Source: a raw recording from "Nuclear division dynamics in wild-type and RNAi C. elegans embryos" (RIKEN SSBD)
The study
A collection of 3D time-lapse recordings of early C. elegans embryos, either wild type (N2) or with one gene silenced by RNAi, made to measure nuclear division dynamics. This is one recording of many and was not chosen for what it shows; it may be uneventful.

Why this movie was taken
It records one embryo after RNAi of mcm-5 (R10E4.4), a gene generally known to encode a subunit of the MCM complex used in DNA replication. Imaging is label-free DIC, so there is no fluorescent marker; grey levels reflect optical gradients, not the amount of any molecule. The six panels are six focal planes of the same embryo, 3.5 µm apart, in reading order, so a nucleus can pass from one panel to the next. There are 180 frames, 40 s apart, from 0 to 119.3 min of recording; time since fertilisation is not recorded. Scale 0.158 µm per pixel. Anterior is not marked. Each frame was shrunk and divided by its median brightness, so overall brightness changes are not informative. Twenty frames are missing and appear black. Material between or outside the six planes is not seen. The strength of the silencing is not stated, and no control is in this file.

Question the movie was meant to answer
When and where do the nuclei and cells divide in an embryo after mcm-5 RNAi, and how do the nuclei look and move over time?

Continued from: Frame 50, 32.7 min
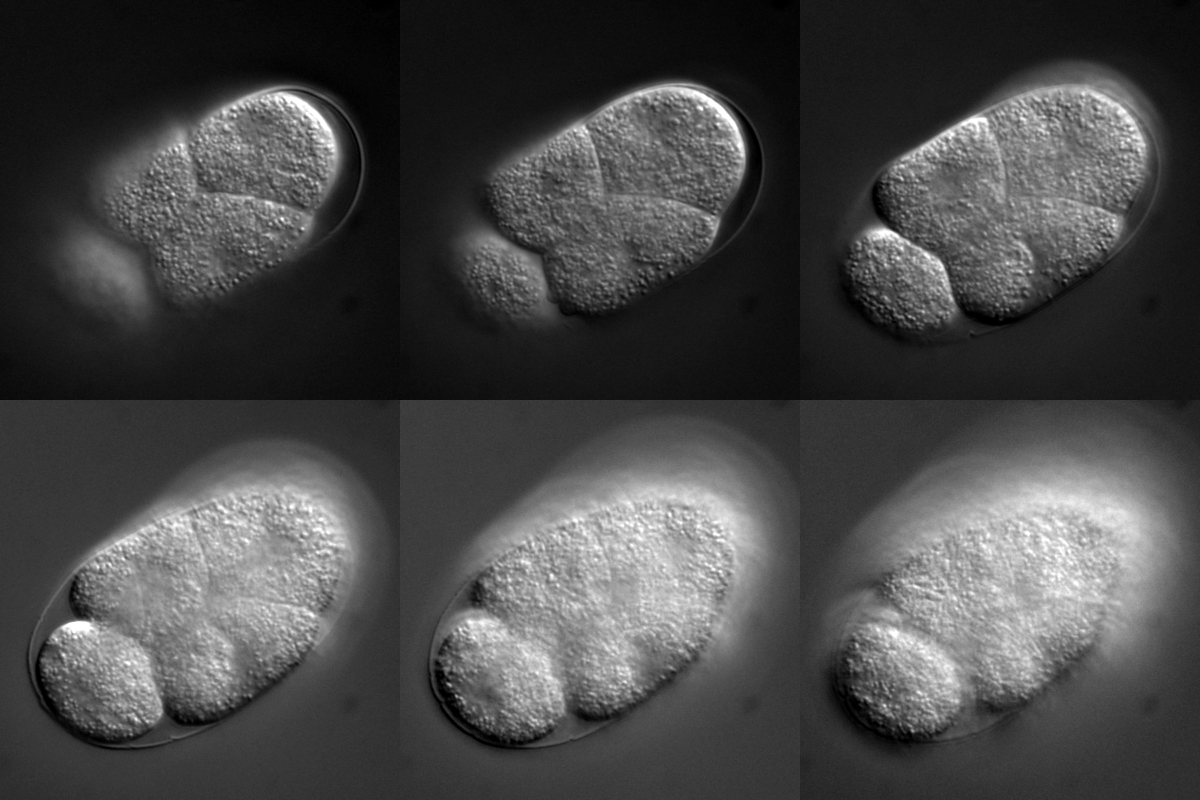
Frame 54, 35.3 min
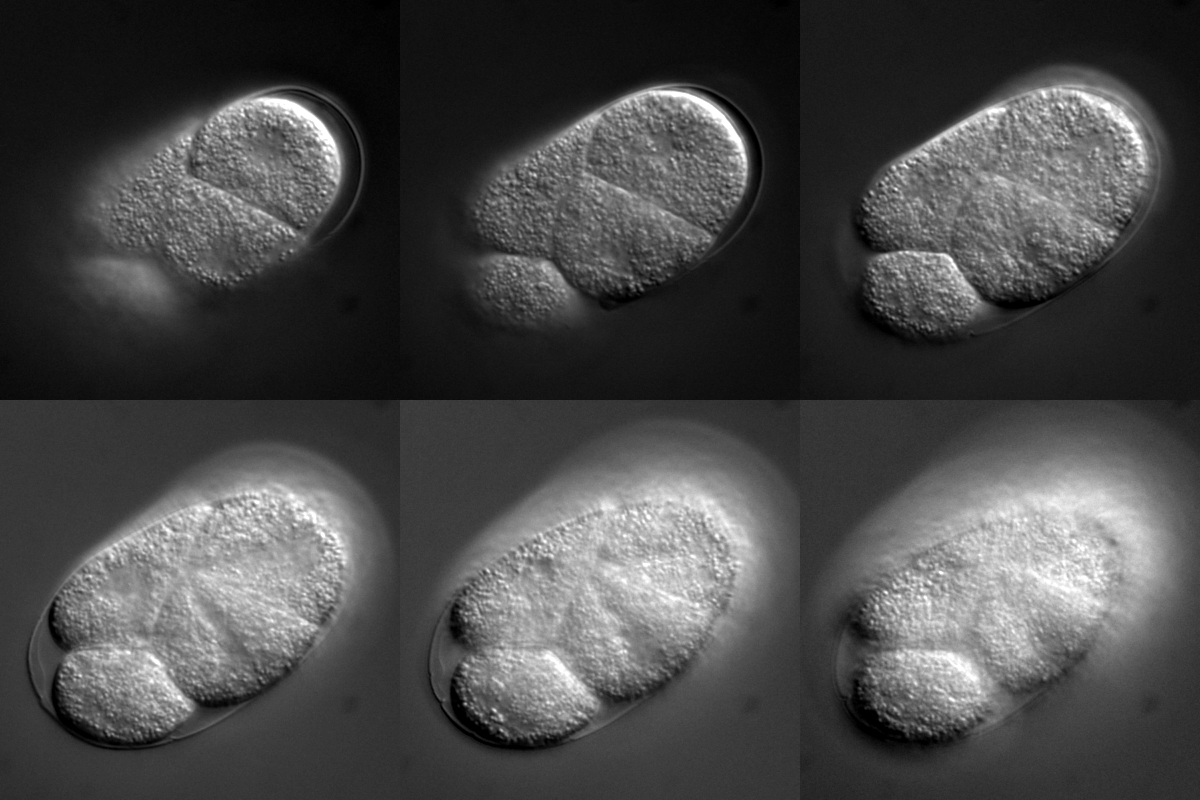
The embryo rearranges without dividing: its four cells pack more tightly and exchange contacts. P2, rounded just after cytokinesis, flattens into an angular cell between 33.3 and 34.7 min, shifting a few micrometres along the shell as the neighbouring cell extends toward the posterior pole beside it. Falling cortical tension after division probably lets adhesion pull the surfaces together inside the confining shell.

The border between the anterior cell, ABa, and the neighbour flanking it becomes straight and oblique. That neighbour's hidden posterior edge now emerges as an arc, so its outline is clear. It is continuous with AB's posteriorly displaced daughter and is therefore probably ABp, which leaves the elongated cell beside P2 as EMS. In deeper planes smooth streaks fan out from a central junction; these are probably overlapping borders seen at an angle, rather than new furrows.

About ten minutes after AB divided, its daughters still show only hazy granule-poor areas. Wild-type daughters at this age hold large, round nuclei that span more than one of these focal planes, so hiding between planes is an unlikely explanation. Small or malformed nuclei carrying poorly replicated, unevenly shared DNA are more plausible.

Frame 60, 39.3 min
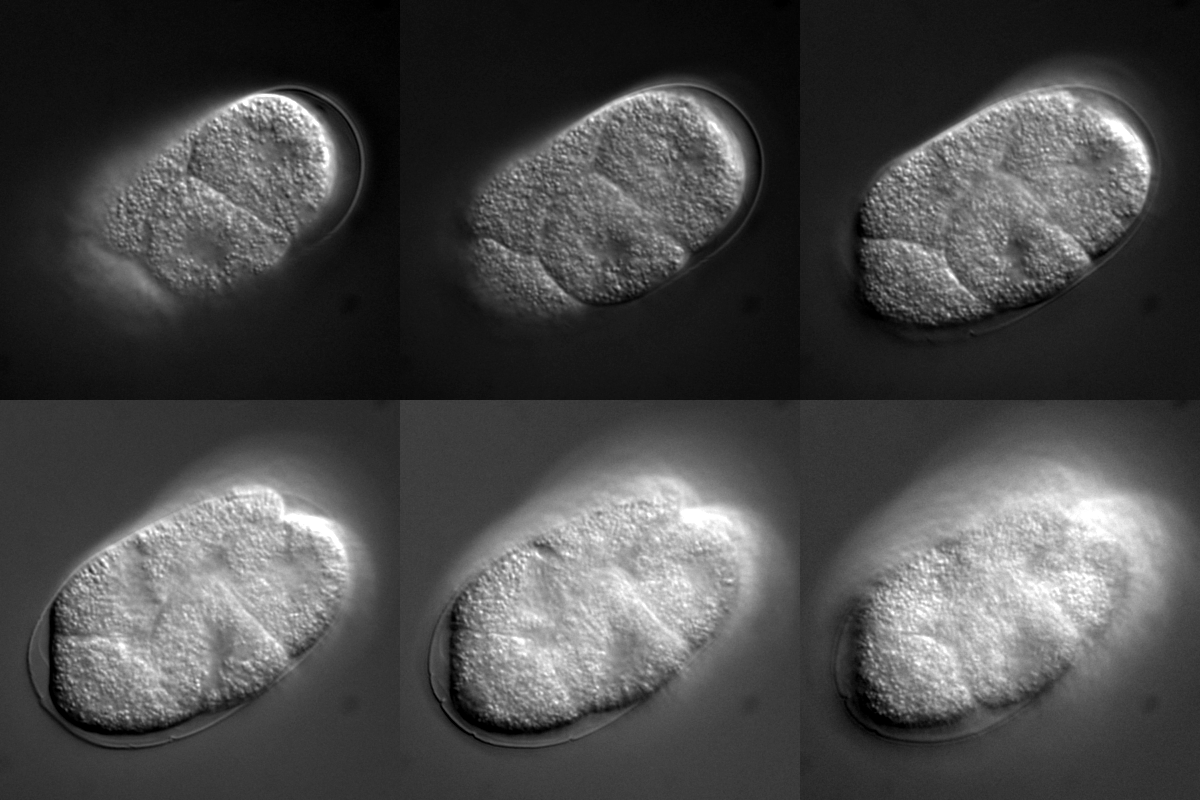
ABa appears to begin cytokinesis: between 38.7 and 39.3 min a sharp notch forms in its free outer surface in the deeper planes, well away from its neighbour's border. Local actomyosin contraction would explain such an abrupt indentation, although the furrow is not complete and a transient cortical contraction remains possible. The flanking cell sharing the straight border with ABa develops compact granule-poor spots from about 37.3 min, perhaps spindle poles, and its outer corner indents. Near-synchrony suggests this is ABp, leaving the elongated cell beside P2 as probable EMS.

This onset comes about 15 min after AB's division, close to a typical wild-type AB-lineage cycle, so these cells seem much less delayed than P1. They may keep cycling despite poorly replicated DNA, since large, round nuclei were never clear.

Meanwhile, P2 presses against its neighbours, and by 37.3 min the posterior cleft has largely closed, completing the compaction seen earlier. Neither P2 nor EMS clearly furrows.

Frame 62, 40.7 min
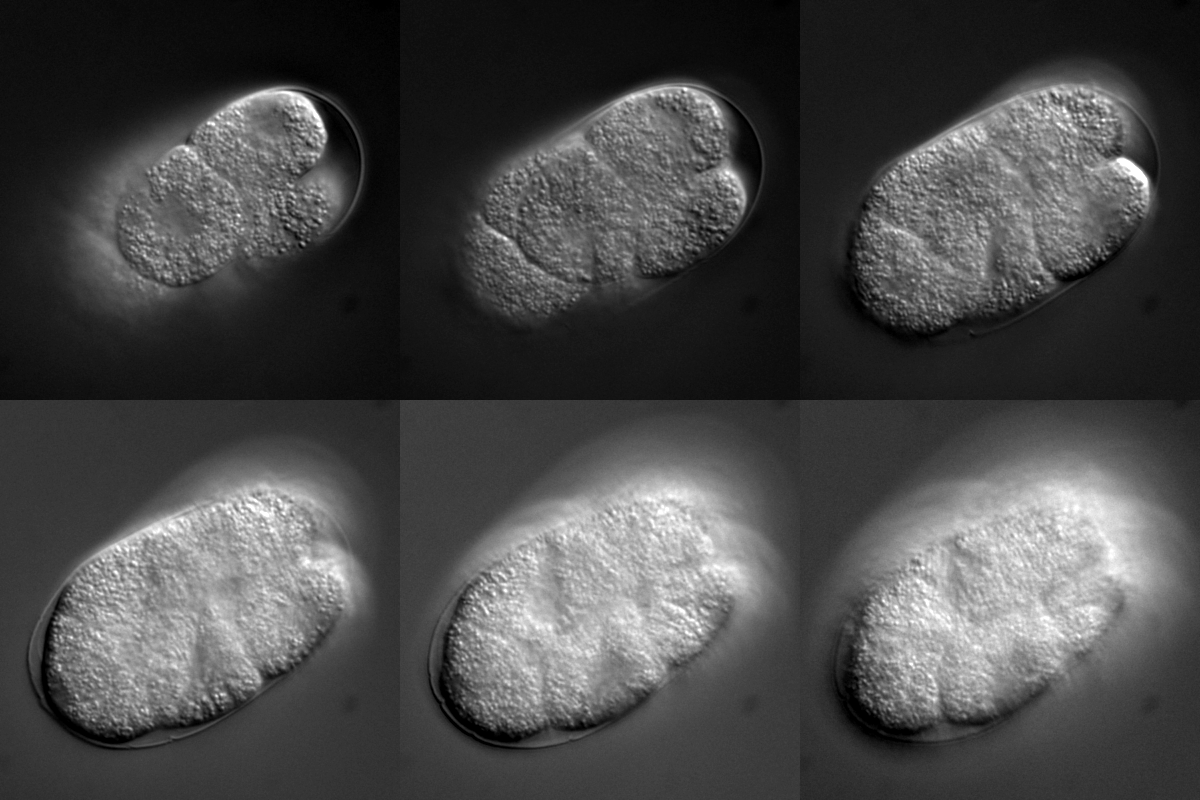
ABa is now clearly in cytokinesis, which rules out a transient contraction as the cause of its notch. The furrow spreads from the deeper planes into the shallowest within 80 s and splits ABa's anterior end into two rounded lobes. It also shifts around the anterior surface, so the dividing cell appears to rotate as it constricts.

ABp is probably dividing nearly in step. Its shallow part rounds up and slides several micrometres posteriorly, while a wedge of cytoplasm remains deeper along the shell, beside ABa's lower lobe. These are probably its two daughters, stacked in depth, although the furrow between them is not seen directly. In wild type, chiral cortical flows skew both AB-daughter divisions together, which helps set left-right asymmetry; a similar skew is plausible here, but its handedness cannot be judged.

The hazy granule-poor areas in the lobes show no nuclear outline. EMS and P2 still lack clear furrows, so AB descendants keep cycling ahead of the P1 lineage.

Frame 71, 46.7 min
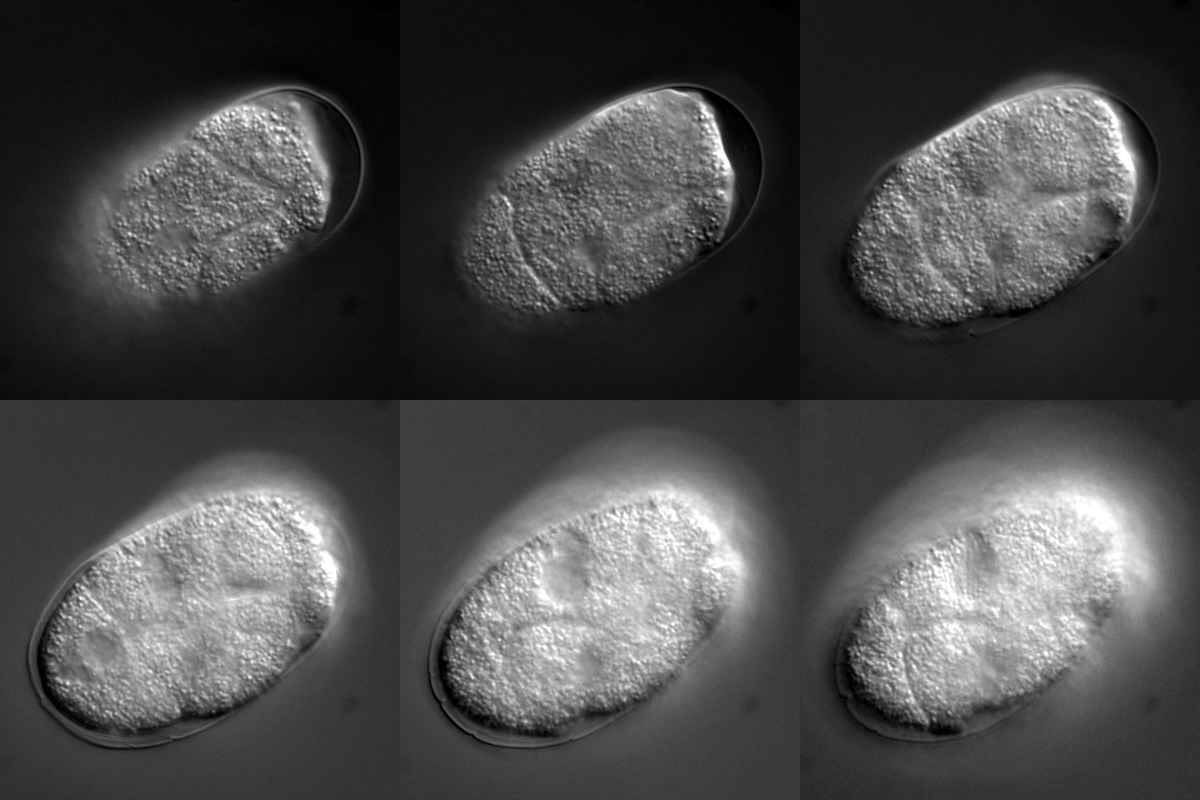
The embryo settles into probably six cells, as the new AB granddaughters finish separating and pack together. At 42.7 min ABa's two daughters are still rounded lobes with a deep cleft between them. By 44.0 min their free surfaces look briefly uneven, and from 45.3 min they form one nearly smooth anterior face, with a long straight border running inward between them. As after earlier divisions, falling cortical tension probably lets adhesion widen the contacts. The cleft vanishes while the border persists, so cytokinesis has not regressed.

Deeper in the embryo, a smooth oval area persists from 42.7 min in a mid-embryo cell, either EMS or ABp's deep daughter; their borders cannot be followed securely. A rounder area with a fairly distinct rim emerges near the posterior end by 46.7 min, probably P2's nucleus. If so, nuclei can re-form here despite MCM-5 loss. DNA content remains unknown.

Neither P1 daughter clearly furrows. About 14 min after their birth, this is not yet clearly late, since wild-type EMS and P2 divide roughly 16–18 min after P1, so a second P-lineage delay remains untested.

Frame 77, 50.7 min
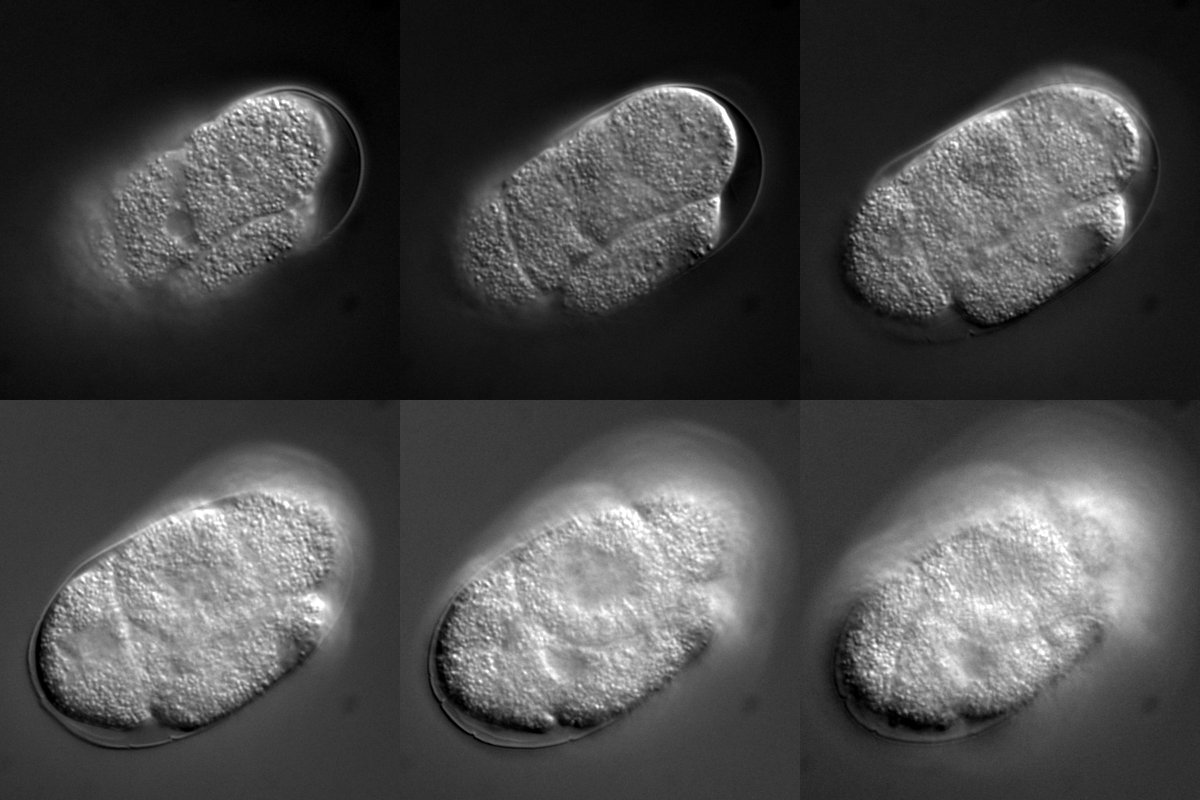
A deep mid-embryo cell, EMS or an ABp daughter, now appears to enter mitosis. Its nucleus grows into a large, smooth, round compartment between 47.3 and 48.7 min, so an envelope did re-form. By 50.7 min this has spread into a broader, soft-edged granule-poor zone while the cell rounds up. Envelope breakdown and growth of a spindle that excludes yolk granules would explain this; there is no furrow or elongation yet.

This comes about 18 min after P1 divided and at least 10 min after the ABa furrow. Wild-type EMS divides about 5 min after the AB pair, so if this is EMS, the lag inherited from P1 has persisted and perhaps grown. If it is an ABp daughter, its timing is ordinary. The large nucleus, unlike the hazy areas in AB's daughters, leans toward EMS, but only weakly.

The neighbours' packing loosens too: the border between the anterior cells becomes long and oblique, and clefts reopen at the surface by 50.7 min. Rounding of the mitotic cell, or rising tension in the AB cells themselves, could cause this. P2's nuclear area becomes fainter, so its stage is uncertain; it has not furrowed.

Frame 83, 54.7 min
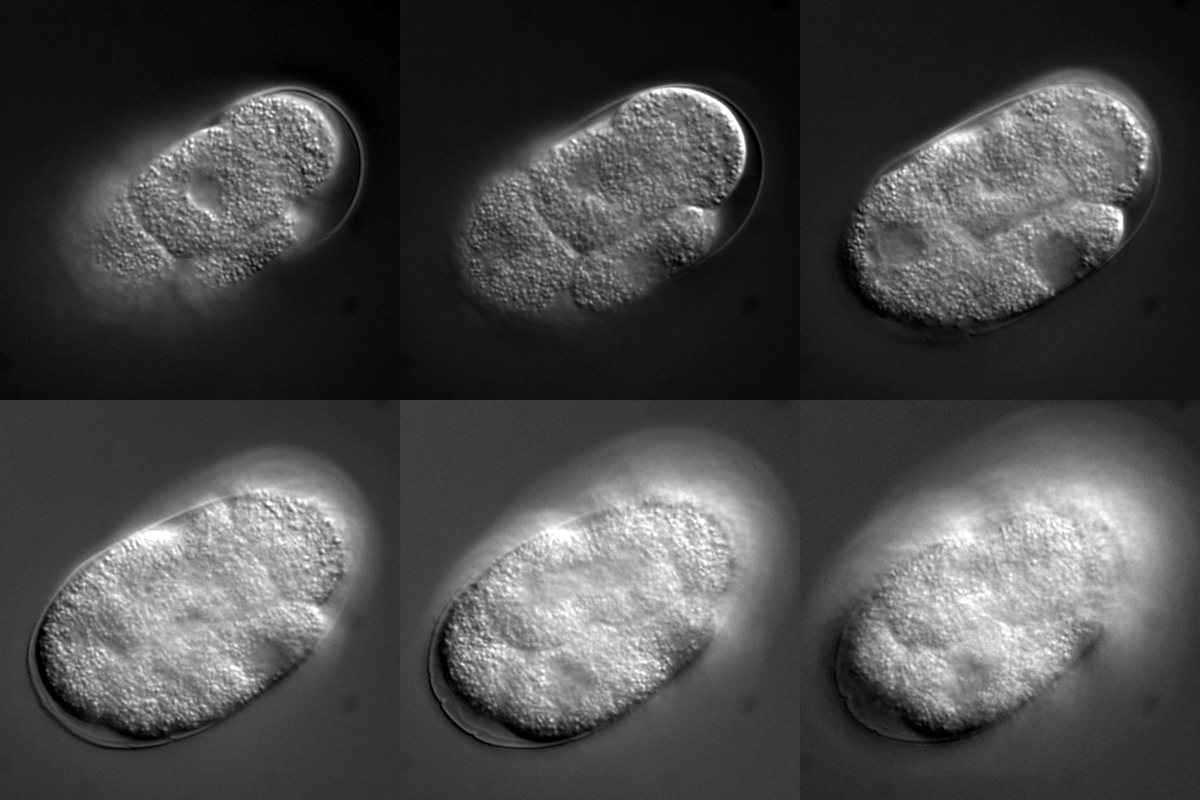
The deep mid-embryo cell moves from mitotic entry into anaphase. Its round granule-poor zone persists through 52.7 min, then stretches along the embryo's long axis by 53.3–54.7 min as the cell's posterior edge bulges into its neighbour. Spindle elongation would explain both changes. If this cell is EMS, the axis is the normal one, which signalling from P2 sets in wild type; it could instead be an ABp daughter. A notch on its free surface by 54.0–54.7 min, over the stretched zone, is probably an early furrow, though cytokinesis is not complete.

A rounded nuclear area at the posterior end sharpens and is still rimmed at 54.7 min. If this is P2, it remains before envelope breakdown some 22 min after birth, whereas P2 in a wild-type recording had divided by about 18 min. That supports continued delay in the germline branch.

An anterior AB granddaughter's smooth area enlarges while its tip rounds into a lobe. About 15 min after the ABa furrow, this could be preparation for, or entry into, its next mitosis; no completed division is visible.

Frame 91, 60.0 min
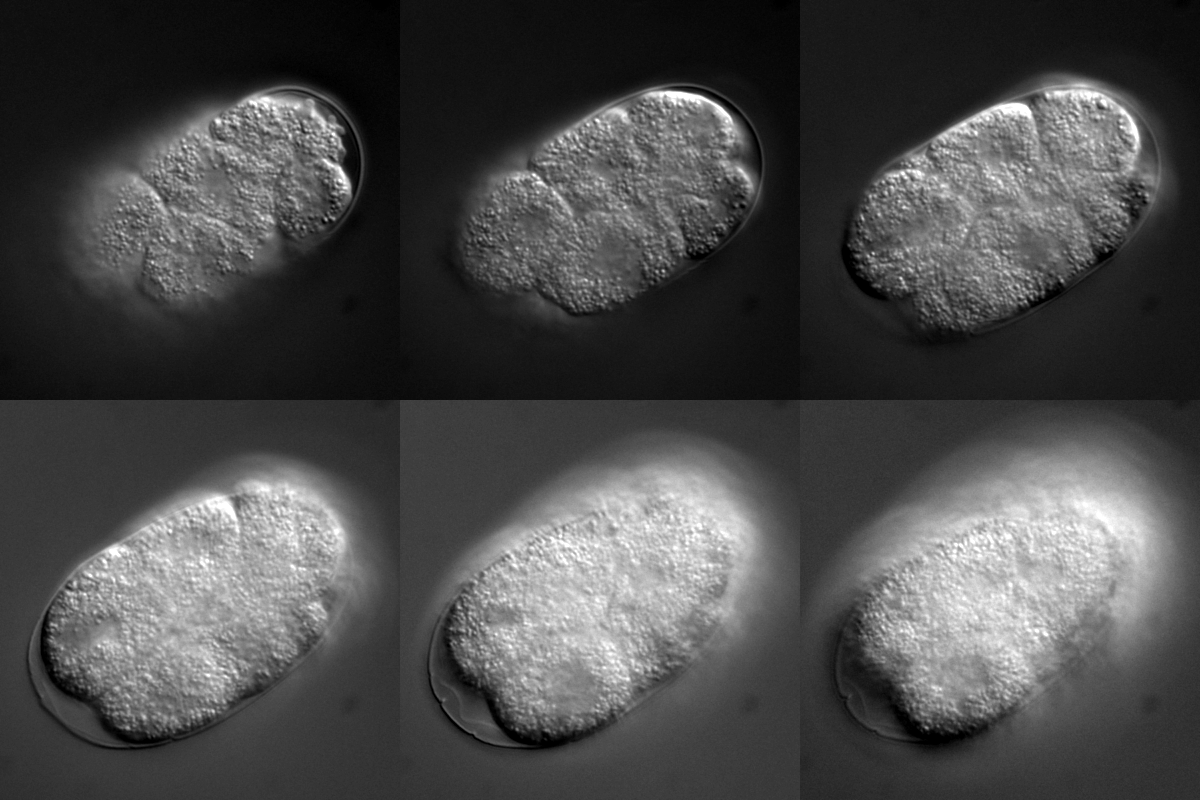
The deep mid-embryo cell finishes dividing, an anterior AB granddaughter follows, and P2, the probable germline cell, enters mitosis. In deeper planes the surface notch over the elongated cell deepens from 55.3 min, and by 56.7 min a straight border runs inward from it, splitting the cell across the embryo's long axis. At the anterior tip a furrow opens at about 56.0 min and isolates a rounded lobe by 57.3 min. The near-coincidence, about 16–17 min after ABa's furrow, would suit a shared AB round, so the deep cell could be an ABp daughter instead of EMS.

P2's nucleus stays round and sharply rimmed through about 57.3 min, becomes less distinct at 58.0, and by 59.3–60.0 min has given way to a broad, soft granule-poor zone, fitting envelope breakdown. P2 also rounds up and a cleft opens beside it, as expected when mitotic cortical tension rises. This comes about 27 min after its birth; P2 in a wild-type recording divided at about 18 min. The germline delay therefore recurs, consistent with continued checkpoint activity after MCM-5 loss; in other work that response is strongest in the P cells (PMC5058509).

A separate shallow central cell keeps a rounded clear nucleus until 58.0 min before it blurs, so it too is probably entering mitosis.

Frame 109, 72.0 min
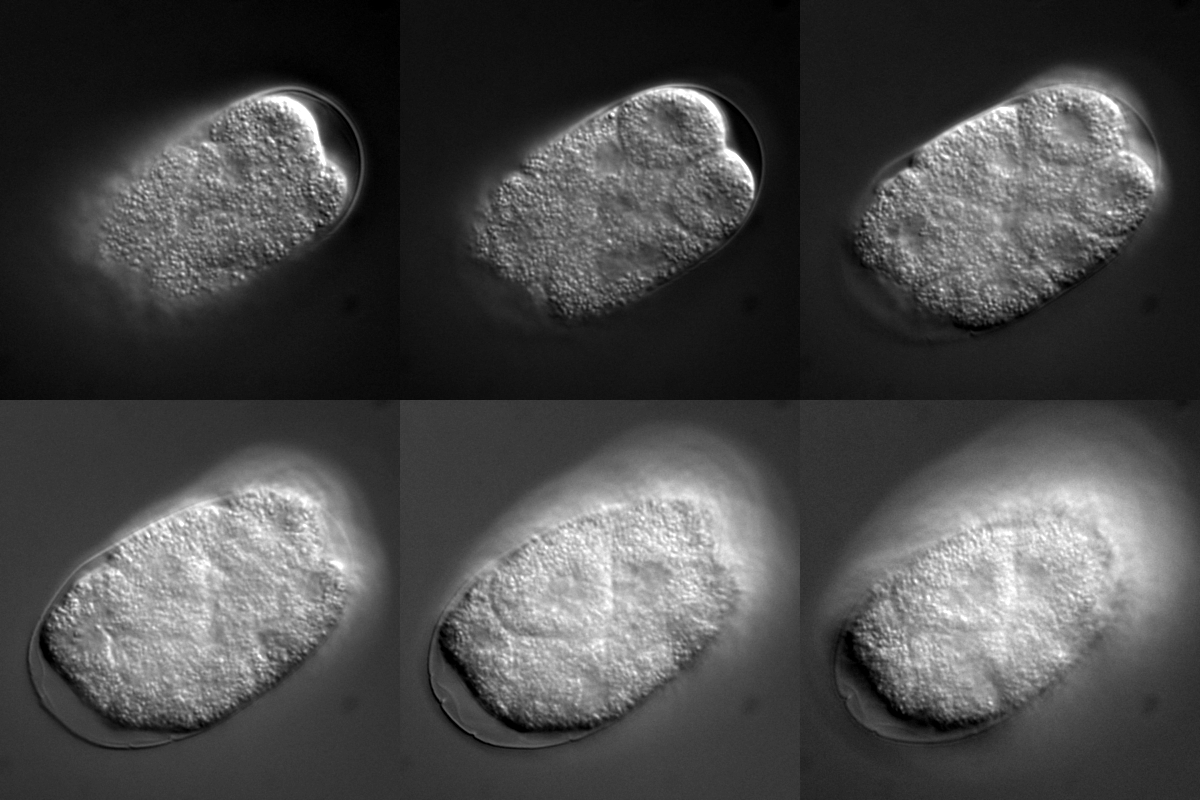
P2 completes an unequal division, cutting off a small cell, probably P3, at the posterior pole. By 64.0 min a granule-poor band extends inward from that end, probably an elongated spindle region. By 64.7–65.3 min the small cell bulges out between deep clefts, and by 68.0 min a continuous border encloses it. Unequal division indicates that P-lineage polarity survives, with no block once mitosis begins. P2's cycle has lasted about 33 min, against about 18 min in a wild-type recording, strengthening the case for repeated germline delay. P3 then flattens against its neighbours and by 72.0 min contains a small rounded area, probably a re-formed nucleus.

A shallow cell flanking P2 probably divides around 62.0–64.0 min, when a cleft cuts in beside its rounded portion and then smooths over. I cannot say whether it is EMS or an AB descendant.

A persistent notch forms between two anterior AB descendants from 68.0 min, perhaps an older border reopening. Round, rimmed nuclei are visible in an anterior cell and, by 72.0 min, in a deeper cell beside the straight border left by the earlier mid-embryo division. Envelopes are therefore intact there, although their DNA content remains unknown.

